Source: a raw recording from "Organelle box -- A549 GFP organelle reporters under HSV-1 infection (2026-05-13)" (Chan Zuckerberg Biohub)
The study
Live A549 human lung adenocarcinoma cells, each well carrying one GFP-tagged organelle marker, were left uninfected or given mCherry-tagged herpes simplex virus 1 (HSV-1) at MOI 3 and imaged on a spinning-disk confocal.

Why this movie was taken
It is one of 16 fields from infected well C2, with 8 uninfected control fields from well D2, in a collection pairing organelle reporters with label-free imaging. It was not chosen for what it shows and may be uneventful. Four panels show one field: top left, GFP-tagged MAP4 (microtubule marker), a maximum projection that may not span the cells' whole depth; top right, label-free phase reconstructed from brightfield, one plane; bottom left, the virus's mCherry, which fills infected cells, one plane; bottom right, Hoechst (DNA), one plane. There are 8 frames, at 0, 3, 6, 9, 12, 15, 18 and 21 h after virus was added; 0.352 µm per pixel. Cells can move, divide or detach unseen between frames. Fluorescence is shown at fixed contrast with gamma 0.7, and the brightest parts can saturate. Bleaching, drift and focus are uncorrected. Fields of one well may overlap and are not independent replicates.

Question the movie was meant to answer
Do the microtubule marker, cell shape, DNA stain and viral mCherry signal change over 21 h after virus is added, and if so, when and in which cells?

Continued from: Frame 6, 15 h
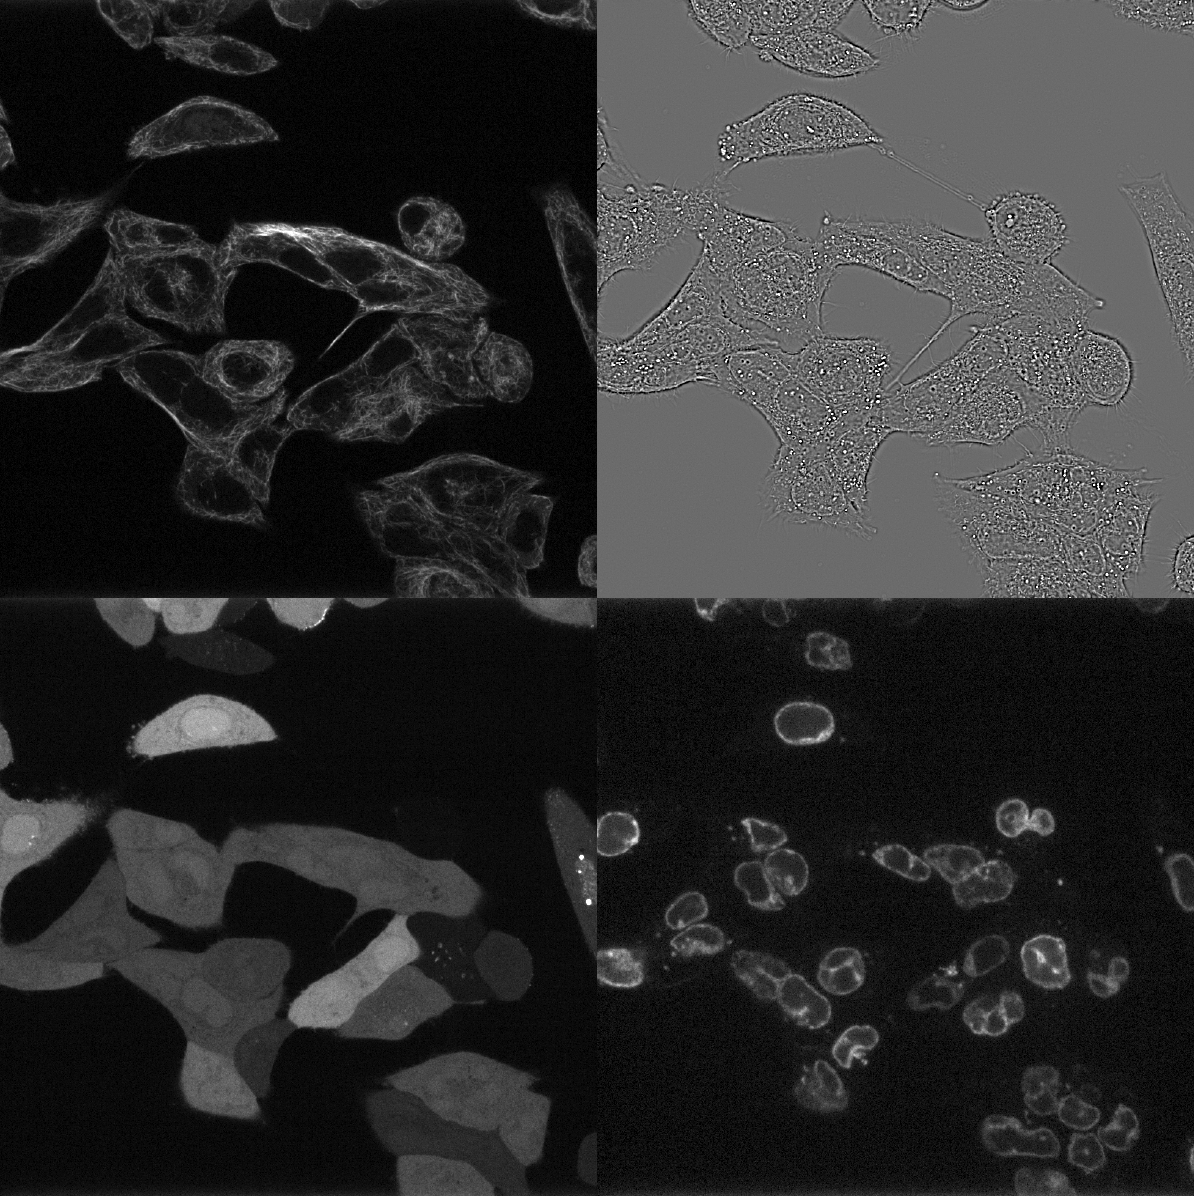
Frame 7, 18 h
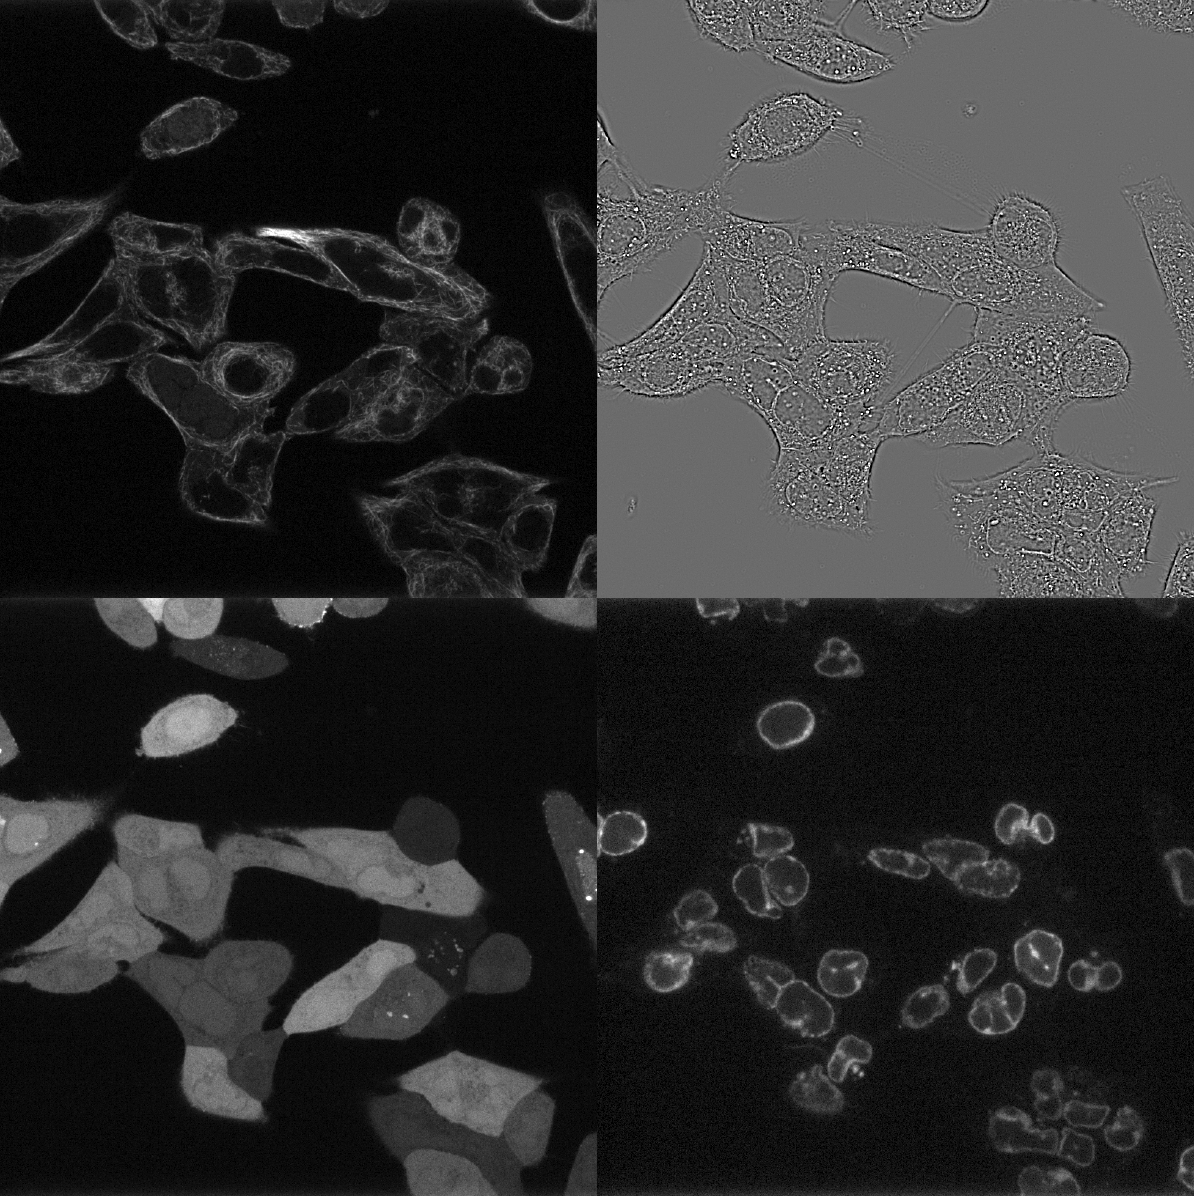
Viral expression is still climbing but unevenly, and sharper differences between neighbours argue that their cytoplasms are separate. The left-side cells and the body above the central gap gained much mCherry. That body now shows a slit and a MAP4 border along its left half, with an mCherry step at that border, so it is probably adjoining cells rather than one syncytium. In the lower-right cluster, the two-nucleus cell has doubled while the right-hand cell hardly changed, so their match at 15 h was a crossing of two time courses. On the left, the spread two-nucleus cell has likewise overtaken the shorter cell below it, which was brighter until now.

The rounded upper-right cell now has faint mCherry, so it was a late expresser. It and the right-tip cell keep smooth, paired nuclear lobes and MAP4 filaments, which argues against late apoptosis.

The isolated upper cell has contracted to an oval, leaving retraction fibres. There and in one central cell, a diffuse MAP4 haze overlies the nuclear region while filaments sit mainly at the margin, probably some MAP4 leaving polymer. Elsewhere the lattice persists. The granule-rich cell remains dim, with brighter puncta.

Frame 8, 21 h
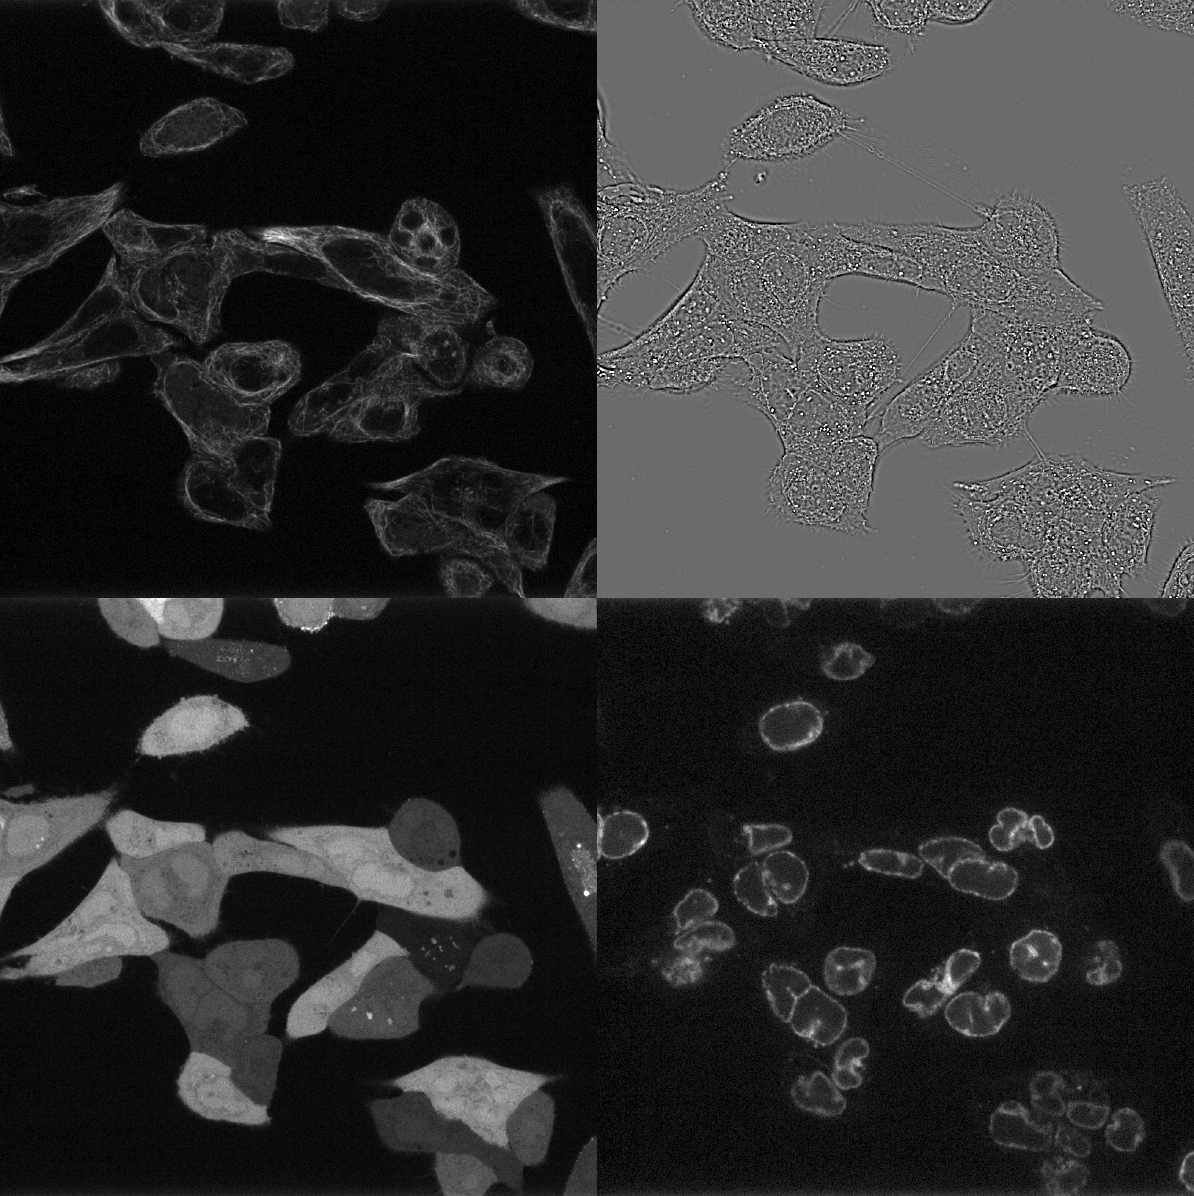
Infected cells keep making viral protein, each at its own pace, so most cytoplasms are still separate. In the left part of the island, the small upper cell has brightened well past the two-nucleus cell beside it, the former rounded body, across a sharp border, so that pair, evenly filled at 12 h, most likely never fused. The spread two-nucleus cell below them now outshines its small lower neighbour about twofold. Small syncytia remain possible in evenly filled two-nucleus bodies, but binucleate cells would look the same.

More mCherry-excluding spots dot the brightest cytoplasms, probably vesicles or vacuoles swelling under late infection or stress.

The rounded upper-right cell has gained lobes: MAP4 encloses several cavities, with chromatin rims in matching places. The right-tip cell's paired lobes have become a small, clumpy nucleus, which could mean degeneration or a different focal plane.

MAP4 now rings the granule-rich cell's nucleus. Its cytoplasm is dim but about three times background, above anything in uninfected cells, so it is very probably infected and expressing weakly. Elsewhere filaments persist and I see no clear lysis. In Vero cells the viral protein ICP0 can dismantle the whole microtubule network (PMC2882321); here, by 21 h, infection has remodelled microtubules, not abolished them.

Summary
HSV-1 uses the host nucleus to copy its DNA and the cytoplasm to make its proteins. Here, each A549 cell went through that takeover on its own schedule. At 0 h, flat cells had dense MAP4 filaments and mostly even chromatin, and one was in metaphase. At 3 h, only one or two cells showed faint mCherry. By 6 h, several nuclei had chromatin at the rim or in strands, fitting viral replication compartments, and cells had narrowed, opening gaps in the island. mCherry spread at 9 h, reached most cells by 12 h, and rose unevenly to 21 h. Most nuclei ended as thin chromatin rims around DNA-poor interiors. MAP4 filaments thinned and shifted toward cell margins and nuclei, with a haze over some nuclei, but the lattice persisted. Two cells rounded by 15 h with lobed nuclei. I saw no mitotic figure after 3 h and no clear lysis. Most neighbours kept separate mCherry levels, so fusion was at most limited.

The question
Yes, all four change. Viral mCherry appears faintly at 3 h, in scattered cells at 6 h and in most by 12 h; the granule-rich cell stays dim but clearly above background from 9 h. Chromatin remodels from 6 h, in cells with at least a trace of mCherry, and in nearly all nuclei by 15–21 h. Cell narrowing is plain at 6 h, including in mCherry-negative cells; rounding shows at 15 h. MAP4 reorganises from 6–9 h, most clearly by 12–21 h. Three uninfected fields from the other well did none of this: cells spread and divided toward confluence, chromatin stayed mostly even and mCherry stayed at background. Their MAP4 signal per cell area fell 16–20% over 21 h, against about 44% here and in two other infected fields, so bleaching explains only part of the loss. The contrast supports infection as the cause, but it rests on one well of each kind, and 3 h gaps leave the order within cells uncertain.

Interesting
1. Nuclear remodelling and first mCherry appear in the same 3 h step (6 h). Nuclei with rims sit in cells with at least a trace of reporter; cells without it mostly keep even chromatin. Replication compartments could form as the reporter first accumulates. Fairly sure of the link, unsure of the order. Image every 20 minutes, fix cells and stain ICP4 and ICP8, and repeat with a polymerase inhibitor.

2. The reporter's rise differs between cells: the two-nucleus body near the island's lower centre gained under 10% after 12 h, while the initially faint cells above the gap rose roughly seven- to fifteenfold by 21 h. Onset varies by more than 3 h between cells even at MOI 5 in other work (PMC5671993). Viral dose, host shutoff or cell state could set each plateau. Fairly sure of the pattern, though thickness and focus affect it. Track volume-corrected mCherry with viral genome counts across several MOIs.

3. The late-expressing upper-right cell rounded and gained nuclear lobes, with MAP4 enclosing matching cavities (15–21 h). Failed mitosis or infection-driven nuclear deformation could explain this. Sure of the lobes, unsure of the cause. Use faster 3D imaging with histone and lamin reporters, comparing uninfected and cell-cycle-arrested cells.

